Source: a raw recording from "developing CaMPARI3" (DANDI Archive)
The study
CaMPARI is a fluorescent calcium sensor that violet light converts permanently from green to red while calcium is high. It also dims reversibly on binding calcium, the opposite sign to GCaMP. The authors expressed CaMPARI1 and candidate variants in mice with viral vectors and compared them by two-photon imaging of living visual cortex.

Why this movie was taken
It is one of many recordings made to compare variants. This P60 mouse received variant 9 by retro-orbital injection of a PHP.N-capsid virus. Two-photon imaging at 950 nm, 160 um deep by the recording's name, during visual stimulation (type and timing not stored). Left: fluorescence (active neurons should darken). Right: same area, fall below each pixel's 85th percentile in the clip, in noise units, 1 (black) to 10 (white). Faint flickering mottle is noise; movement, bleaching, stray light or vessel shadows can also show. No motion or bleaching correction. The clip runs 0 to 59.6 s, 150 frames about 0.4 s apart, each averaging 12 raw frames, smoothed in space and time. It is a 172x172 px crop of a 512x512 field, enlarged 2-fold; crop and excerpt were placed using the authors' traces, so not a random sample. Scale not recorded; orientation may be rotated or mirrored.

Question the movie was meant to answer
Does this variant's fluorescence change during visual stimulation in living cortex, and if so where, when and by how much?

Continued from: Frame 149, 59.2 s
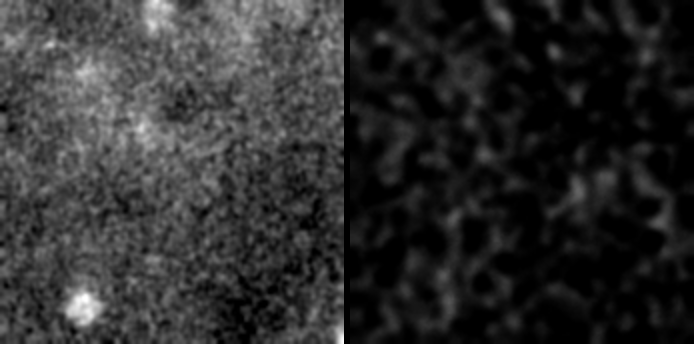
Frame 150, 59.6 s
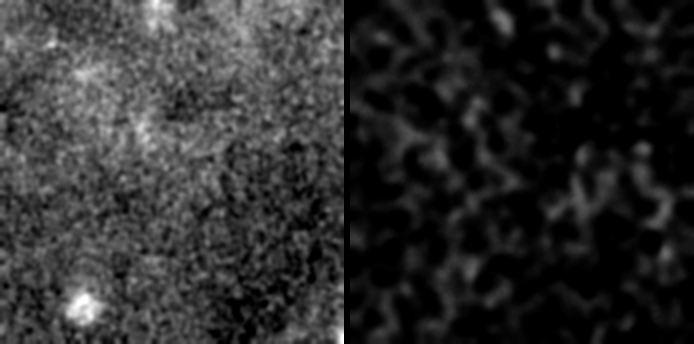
The labelled neuron ends the clip without a convincing whole-cell calcium rise. The fall along its soma edge weakens, and its nuclear centre stays filled in, while a compact patch strengthens in neuropil just beyond the cell, off its visible outline. Calcium in a hidden dendrite could dim the sensor at that patch, but a single final frame cannot establish this, and this last frame is noisier because less averaging is possible at the end of the clip.

In the dim neuropil beyond the haze, the neighbouring falls stay roughly in place but change shape: one stretches and branches, with a separate spot beside it, while the curved band near the edge persists and gains its own spot. Their persistence makes calcium in unseen processes slightly more plausible, but a fixed process should keep its shape, no process is visible there, and noisier final frames make such shapes easier to form. Weak falls also spread through the central haze as the edge-cut process dims slightly, consistent with noise. The clip ends too soon to show whether any of these falls would last.

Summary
CaMPARI variant 9 fills a few cells in this patch of visual cortex. When a neuron spikes, calcium enters and binds the sensor's calmodulin, and the sensor should dim until calcium is cleared and released. The one clearly labelled neuron stays visible from 0 to 59.6 s but loses about 9% of its brightness above the surroundings. Other labelled tissue fades in proportion, so bleaching is the likely cause, though slow focal drift is possible. On top of this the soma swings by about a tenth both ways: down near 12.8, 46.8 and 50.8-54.0 s, and up near 38.8 s. At 46.4-46.8 s a fall covers most of its soma and the base of its dendrite, and weak falls cover it for much of the last 18 s. The field also dims in small steps near 15, 38-42, 50 and 55-59 s, about equally in bright and dim tissue, which points to background light or detection, not calcium. No sideways movement is detectable, and most of the flicker in fine structures is no larger than noise.

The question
The movie answers only partly: it shows no fluorescence change that can be assigned to calcium with confidence. The best candidate is the labelled neuron at 46.4-46.8 s, with a fall of close to a tenth of its brightness above the surroundings lasting about 1.5 s, but its upward swing at 38.8 s is as large. The variant can respond in this animal: in another recording from the same mouse, 140 µm deep, one neuron lost almost 90% of its brightness above the surroundings within about 4 s, recovered halfway in about 8 s, and its fall filled the soma. Nothing comparable happens here. For the parent sensor, CaMPARI1, the typical peak response of visual cortex neurons to gratings was a fall of about 10%, and only about one neuron in eight was significantly tuned [PMC9871923]. A quiet neuron is therefore unsurprising, and a typical response would be hard to separate from this soma's noise in one trial. Stimulus times and averaging over repeats are needed, and the movie does not show that the variant fails.

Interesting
1. The soma-shaped fall at 46.4-46.8 s also reaches the proximal dendrite, as calcium from spiking would, and it stands out from its surroundings more than soma-sized patches of background do. Confidence is low, because the dip is small and brief. Aligning the full recording to the stimulus and averaging trials would test it.

2. The strand's swelling dims by about half relative to its surroundings around 43-48 s, and again at 54.4-55.2 s, with a weak fall over it both times. It could be an axonal bouton taking up calcium, but confidence is low because small background spots sometimes dip as deeply. A calcium-insensitive second fluorophore would separate calcium from focus and noise.

3. The field-wide dimming steps raise many weak falls at once and could be mistaken for neuropil activity. I am fairly confident they are not sensor dimming, because dim tissue loses as much signal as bright tissue. Recording with the stimulus off, or with the screen on and the laser blocked, would show whether light from the display contributes.

